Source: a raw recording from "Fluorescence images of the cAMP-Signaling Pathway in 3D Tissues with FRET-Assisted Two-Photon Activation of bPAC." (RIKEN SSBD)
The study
The authors fuse the light-activated adenylyl cyclase bPAC to mTFP1, which absorbs two-photon light and passes the energy to bPAC (2pabPAC), to aim cAMP production at chosen cells. PKA activity is read with the FRET sensor Booster-PKA in MDCK cysts and mouse liver.

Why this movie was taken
It is one of several control recordings with the Y72L mutant, inferred to disable mTFP1, in mouse liver hepatocytes (in vivo, inferred). Left: sensor brightness (grey). Right: smoothed acceptor/donor ratio over the baseline median, blue 0.85 through cyan, green and yellow to red 1.45 or more; higher means more PKA activity. There are 17 frames: 5 baseline (0-121 s, every 30 s), 5 after local two-photon stimulation of 3 cells (404-516 s, every 28 s), 5 after whole-field one-photon light (583-703 s, every 30 s; mercury lamp, inferred). Black frames 6 and 12 mark the unequal pauses, when light was presumably given; exact times, doses and targets are unknown. Two-photon imaging, 1040 nm; mean of 5 planes 2 µm apart; 0.530 µm/pixel, each panel about 254 µm wide. Motion and bleaching are uncorrected, so bleaching can shift the ratio slowly.

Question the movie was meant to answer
With the Y72L mutant, does PKA activity change after each kind of light, and if so where?

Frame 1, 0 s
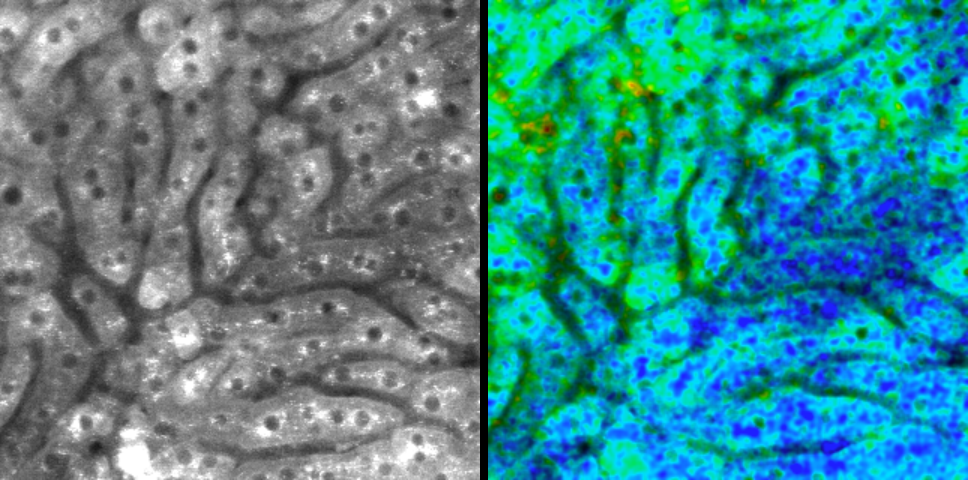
Hepatocytes, the liver's main metabolic cells, lie here in branching plates separated by sinusoids, the blood channels that appear as dark, sensor-free gaps. Booster-PKA fills their cytoplasm but is sparse in the round nuclei, and several cells show two nuclei, as is common in mouse liver. The bright cytoplasmic specks may be sensor aggregates or autofluorescent lysosomes.

In normal liver, glucagon or adrenaline drives adenylyl cyclase to make cAMP, which frees PKA's catalytic subunits to promote glycogen breakdown and glucose output; phosphodiesterases then remove the cAMP. Gap junctions can also pass cAMP between neighbouring hepatocytes. 2pabPAC replaces the hormone with light. If Y72L disables the mTFP1 antenna, two-photon light should no longer reach bPAC efficiently, while one-photon light that bPAC absorbs directly should still raise cAMP.

Before stimulation, PKA activity sits near its baseline in most hepatocytes, with ratios in the low to middle range. It is not uniform: one flank of the field reads somewhat higher, and plates near the centre read lower. This may reflect cell differences or uneven optics and sensor signal. The few high patches near sinusoids and in dim spots are unreliable because little sensor is there. No group of hepatocytes yet stands out as clearly activated.

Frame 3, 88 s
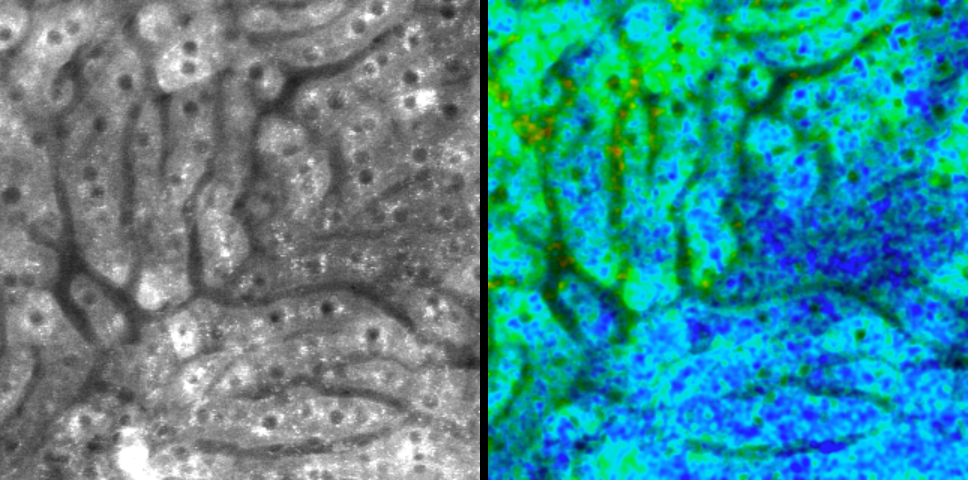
The hepatocytes hold a steady PKA baseline, with cAMP production and breakdown presumably in balance. No cell or group rises, and the dim plates near the centre stay lowest. This is still before stimulation, so it also shows that the 1040 nm imaging light causes no visible activation over about the first minute (the stated 30 s spacing puts this frame near 60 s).

The unevenness now looks partly cellular: one hepatocyte just below the long central sinusoid stays slightly above its neighbours throughout, with an edge that follows the cell outline. Optics alone would rarely respect that border. It may have higher basal PKA activity or a different sensor level. The broader gradient across the field could still be optical.

Some nuclei and sinusoid segments come and go because the living liver shifts through the imaged planes, probably with breathing, so small local ratio changes here should not be read as signalling.

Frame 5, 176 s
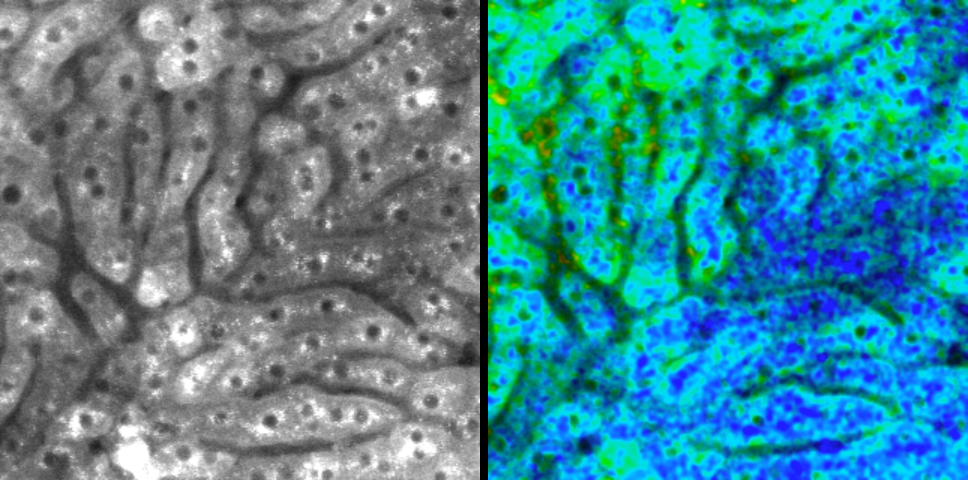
Hepatocyte PKA activity is still at rest. This is the last baseline frame (about 121 s by the stated spacing), so the tissue enters the two-photon stimulation with no cell or group activated. The typical ratio has slipped by about 1%, a little at each frame and in most plates, including those below the long central sinusoid. So steady and widespread a drift is more probably bleaching than falling cAMP; a liver without 2pabPAC, imaged the same way, drifts down just as much.

Sinusoids and nuclei blurred out midway and then returned in nearly the same places, so the liver moved through the imaged planes and came back without lasting displacement. The dim central plates stayed lowest throughout, which suggests a stable local difference or weak signal there.

The hepatocyte I singled out below the sinusoid still reads slightly above the plate beside it, but by only a few percent and by an amount that varies between frames. A compact, sensor-rich cell at the sinusoid junction also stays a few percent above the typical hepatocyte. Either could reflect sensor level or depth as easily as basal PKA activity.

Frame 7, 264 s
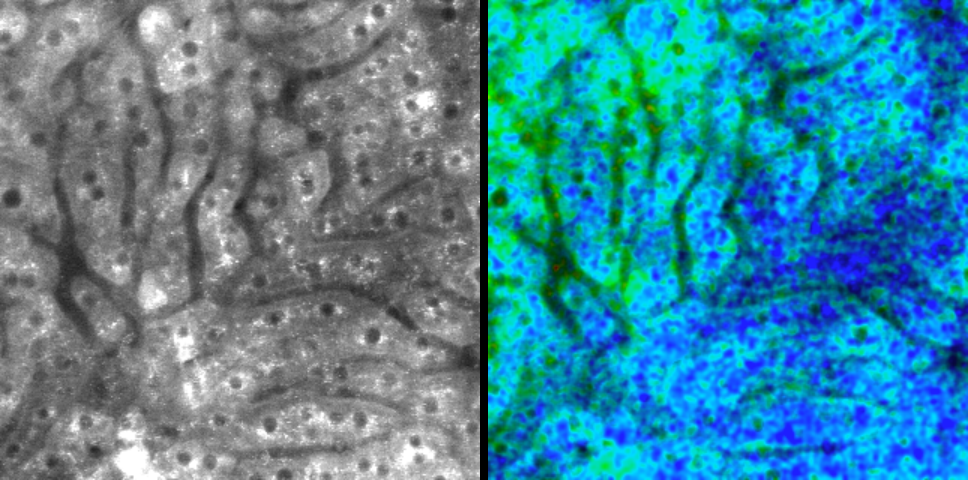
The hepatocytes show no PKA response to the two-photon stimulation. This is the first frame after it, about 404 s by the stated spacing, and no three-cell patch, neighbouring ring or whole plate has risen. In livers carrying intact 2pabPAC, the same kind of stimulation leaves a local patch about 0.2 ratio units above its surroundings, so a response of that size should show here. Ratios are instead about 1-2% lower than at the end of baseline, most clearly in the upper plates on the side away from the brighter flank. A diffuse drop crossing cell borders more likely reflects bleaching or a small shift in depth, which also reshapes some nuclei and sinusoids, than falling cAMP.

This fits a Y72L antenna that cannot pass two-photon energy to bPAC, so cyclase output probably stayed too low to free much PKA. A brief response could have been missed: the unimaged gap lasts nearly five minutes, cAMP made by bPAC in neurons halves in about 10 s (PMC8522238), and the local patches in intact-2pabPAC livers halve in about a minute. Whether these cells carry working bPAC remains untested until the one-photon light.

The compact cell at the sinusoid junction keeps its small excess, with no sign of activation.

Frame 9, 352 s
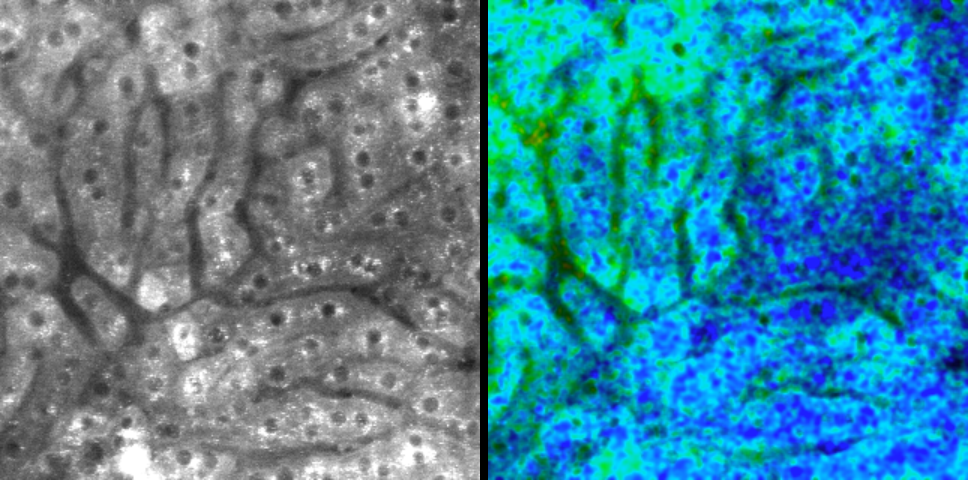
The hepatocytes remain at resting PKA activity about a minute further on (near 460 s by the stated spacing), so no delayed response to the two-photon stimulation has appeared. cAMP leaking through gap junctions would raise a ring of neighbours around the targeted cells, and a fading response would leave a patch sinking back to baseline. Neither is visible; the plates right of the central sinusoids simply stay lowest. This makes a slow or long-lasting response unlikely, but one that ended within the unimaged gap remains possible.

The typical ratio has stayed level over this minute, just below its baseline value, so the downward drift has slowed rather than continued. Several sinusoids blurred and then sharpened again as the liver moved through the imaged planes. The compact cell at the sinusoid junction stays only a few percent above the typical hepatocyte, a difference it already had at rest. The raised ratios along sinusoids still come from areas with little sensor.

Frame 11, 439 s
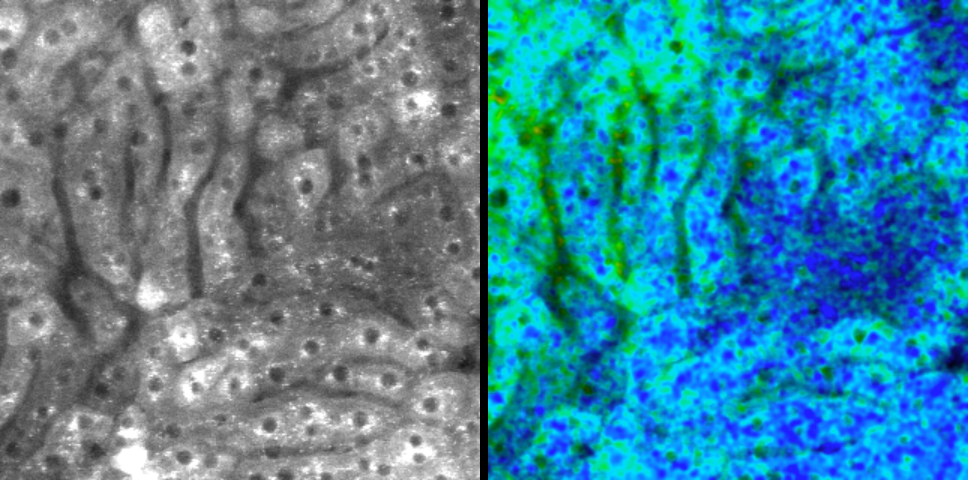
The hepatocytes still show no PKA response as the two-photon phase ends. This is its last frame (near 516 s by the stated spacing), so across nearly two minutes of imaging, no three-cell patch or spreading ring has appeared. That is what a disabled antenna predicts, although the cells' capacity to respond to cAMP is still untested. The whole-field one-photon light, presumably given next, should show whether bPAC and the sensor work here.

The liver now sits at a slightly different depth: the long sinusoid right of the junction has faded, while nuclei in the plates below it have sharpened. One rounded hepatocyte right of the central sinusoids stands out with a crisp border and a ratio slightly above the low-reading plates beside it. It already read this way before stimulation and is also richer in sensor, so it is probably an expression or depth difference, not a newly activated cell.

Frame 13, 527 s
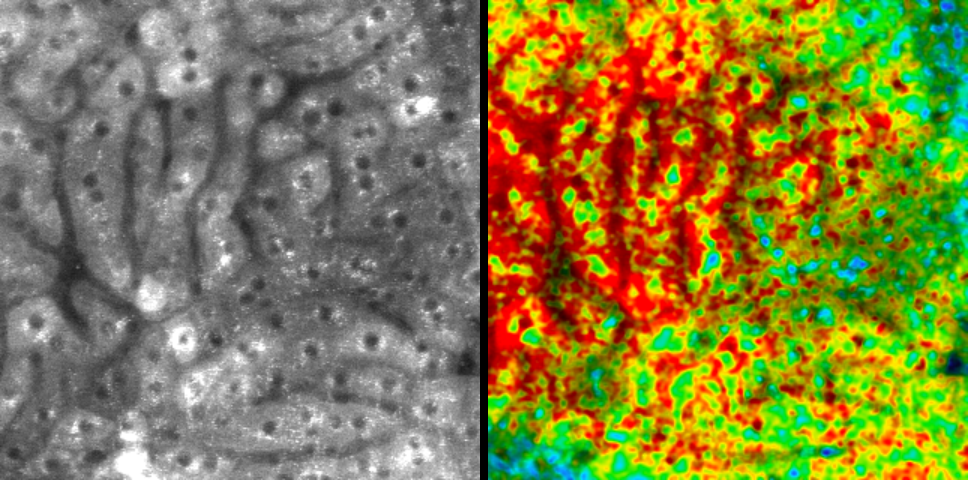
The hepatocytes now show a strong, nearly field-wide rise in PKA activity in the first frame after the one-photon light (near 583 s by the stated spacing). The typical ratio goes from 0.96 to 1.32 with no single source, as expected if the light excites bPAC directly in many cells at once. cAMP then frees PKA, which phosphorylates the sensor. A liver without 2pabPAC given the same kind of light rises by only about 0.04, so most of this rise probably needs bPAC, and lamp effects on the sensor can explain little of it. So bPAC and sensor both appear to work here, and the earlier two-photon silence fits a disabled antenna better than unresponsive cells.

Ratios are highest on the flank that already read higher, where parts reach the top of the scale. Measured from each region's own resting level, however, the rise is similar across the flank and central plates, about 0.34 to 0.39, and smaller only at the opposite edge and in one corner, perhaps from uneven illumination or bPAC expression. The low plates right of the central sinusoids rise almost as much, by about 0.32. Many remaining low spots coincide with cytoplasmic specks, which read low before the light too and rise less than the cytoplasm around them, favouring autofluorescent lysosomes or poorly responding sensor aggregates. High ratios in the sinusoids probably come from surrounding hepatocytes.

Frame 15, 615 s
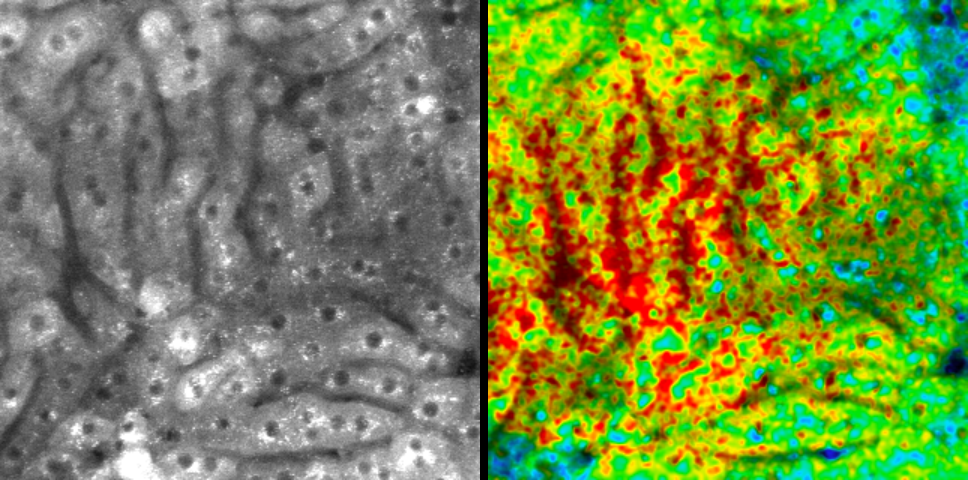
The hepatocytes' PKA activity is already falling from its peak, although nearly all the tissue remains well above baseline about a minute after the first post-light frame (near 643 s by the stated spacing); across the field, more than four fifths of the rise is left. The decline appears first in the plates at the upper part of the strongly responding flank and at the far lower corner, then spreads to the rest of that flank and the lower plates. Plates around the central sinusoids and their junction hold almost all of their rise, and the compact sensor-rich cell there has not fallen at all. bPAC has probably shut off in the dark, letting phosphodiesterases clear cAMP and phosphatases reset the sensor. The uneven fall may reflect different cAMP loads or clearance: where cAMP was highest, PKA could stay saturated for longer. The liver has also shifted in depth, blurring nuclei on the upper flank.

This reversal argues against lasting donor bleaching as the main cause of the rise; in a liver without 2pabPAC the small rise after the lamp hardly falls. It also keeps my reading of the two-photon silence cautious: a smaller local response, which neighbours can also dilute, could have ended within the nearly five-minute gap, whereas the gap around the one-photon light was only about 67 s.

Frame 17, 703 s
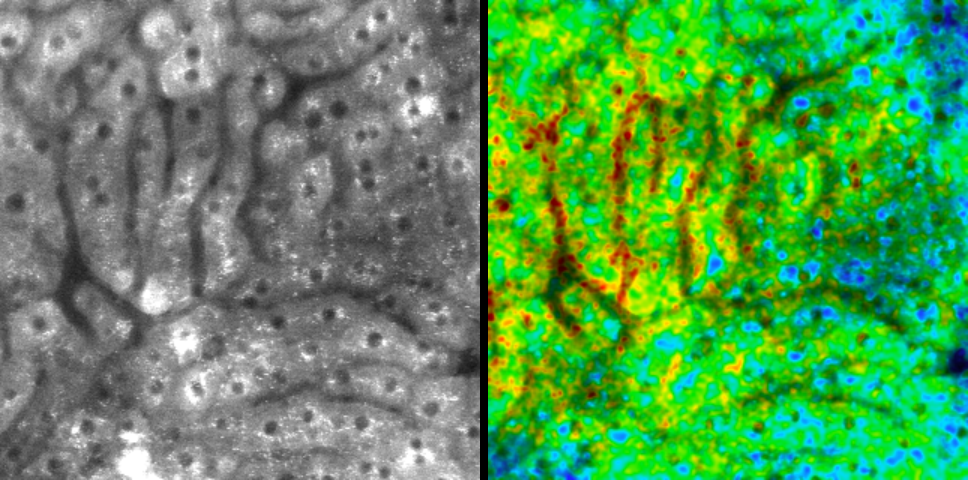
The hepatocytes' PKA activity is returning toward rest but is only about halfway there in this last frame, two minutes after the first post-light image: the typical ratio is near 1.16, against 1.32 just after the light and 0.96 before it. The plates around the central sinusoids, which stayed high longest, fall fastest in the first half-minute and more slowly after that, yet still keep nearly two thirds of their rise. That pattern fits phosphodiesterases clearing cAMP while phosphatases strip the sensor, with no sign of continued bPAC activity. In neurons, a PKA response to a brief light pulse on a related cyclase took about 10 minutes to end (PMC8522238), so unfinished recovery is expected. The lower plates and far edge read lower in absolute terms but also keep about half of their smaller rise. The sharpest remaining highs trace sinusoids, where sensor is scarce, so they are poor evidence of lingering PKA activity. Nuclei and sinusoids have sharpened, so a depth change may contribute locally, but hardly to so broad a fall.

Overall, the movie shows a reversing, field-wide one-photon response and no detectable two-photon response. This supports a disabled antenna, but a brief two-photon response within the unimaged gap cannot be excluded.

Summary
In hepatocytes, cAMP from adenylyl cyclase frees active PKA, which phosphorylates Booster-PKA. Phosphodiesterases and phosphatases then reverse the signal. Here light-driven bPAC presumably replaces the hormone. Times follow the stated spacing.

From 0 to 121 s the hepatocytes held a baseline that slipped by about 1%, with one flank reading higher and the plates right of the central sinusoids lowest. From 404 to 516 s, after two-photon stimulation, no cell, ring of neighbours or plate rose, and ratios sat a further 1-2% lower, probably through bleaching or depth change. At 583 s, after whole-field light, PKA activity was high across most plates (typical ratio 0.96 to 1.32), with the smallest rise at the far edge and in one lower corner. By about 643 s it had begun to fall, at the upper plates first, and by 703 s it had lost nearly half of its rise (1.16), probably as cAMP was cleared and the sensor dephosphorylated. Recovery was incomplete everywhere when the movie ended.

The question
Partly answered. After two-photon light, I saw no PKA rise anywhere (frames labelled 264–439 s, against baseline at 0–176 s). After one-photon light, PKA activity rose across most of the field, by 0.3 to 0.4 in most plates and about 0.2 at the far edge (527 s), and was falling by 615–703 s. This fits an antenna disabled by Y72L, with bPAC still directly excitable.

Control recordings support this. Two livers with intact 2pabPAC showed a local patch about 0.2 above its surroundings after two-photon light, one of them after a similar five-minute gap. A liver without 2pabPAC rose by only about 0.04 after the lamp and hardly fell again, so most of the one-photon rise here probably came from bPAC.

The two-photon result is less certain: the targets are unknown, and since those local patches halve in about a minute, the gap of nearly five minutes could hide a brief response. Of two other Y72L livers with gaps of about 80 to 95 s, one showed no rise and one a faint patch (about 0.07) that faded, so the mutant may not be completely silent.

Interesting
1. The one-photon response was weaker at one edge and in one corner but otherwise fairly even once each region's resting ratio is subtracted, although the brighter flank partly reached the top of the scale and its rise may be underestimated. Liver zonation in bPAC expression or phosphodiesterase activity is possible, but uneven lamp light is at least as likely. Confidence in a biological cause is low. Rotating the field under the lamp and staining for glutamine synthetase or E-cadherin would separate these.

2. Recovery differed between regions: a minute after the first post-light frame, plates around the central sinusoids kept nearly all of their rise, while the upper flank had lost about 30%. Where cAMP was highest, PKA may have stayed saturated longer; clearance rates or depth changes may also contribute. Confidence is moderate that the difference is real, low about its cause. Motion-corrected, longer imaging with phosphodiesterase inhibitors and a direct cAMP sensor would test this.

3. Many low-ratio spots within responding hepatocytes overlapped bright cytoplasmic specks, which already read low before the light and rose less than the surrounding cytoplasm. These may be autofluorescent lysosomes, often clustered near bile canaliculi in liver, or sensor aggregates that PKA modifies poorly. Confidence is moderate that they are not ordinary responsive sensor. Sensor-free liver, a lysosomal dye and a phosphorylation-dead sensor would distinguish them.

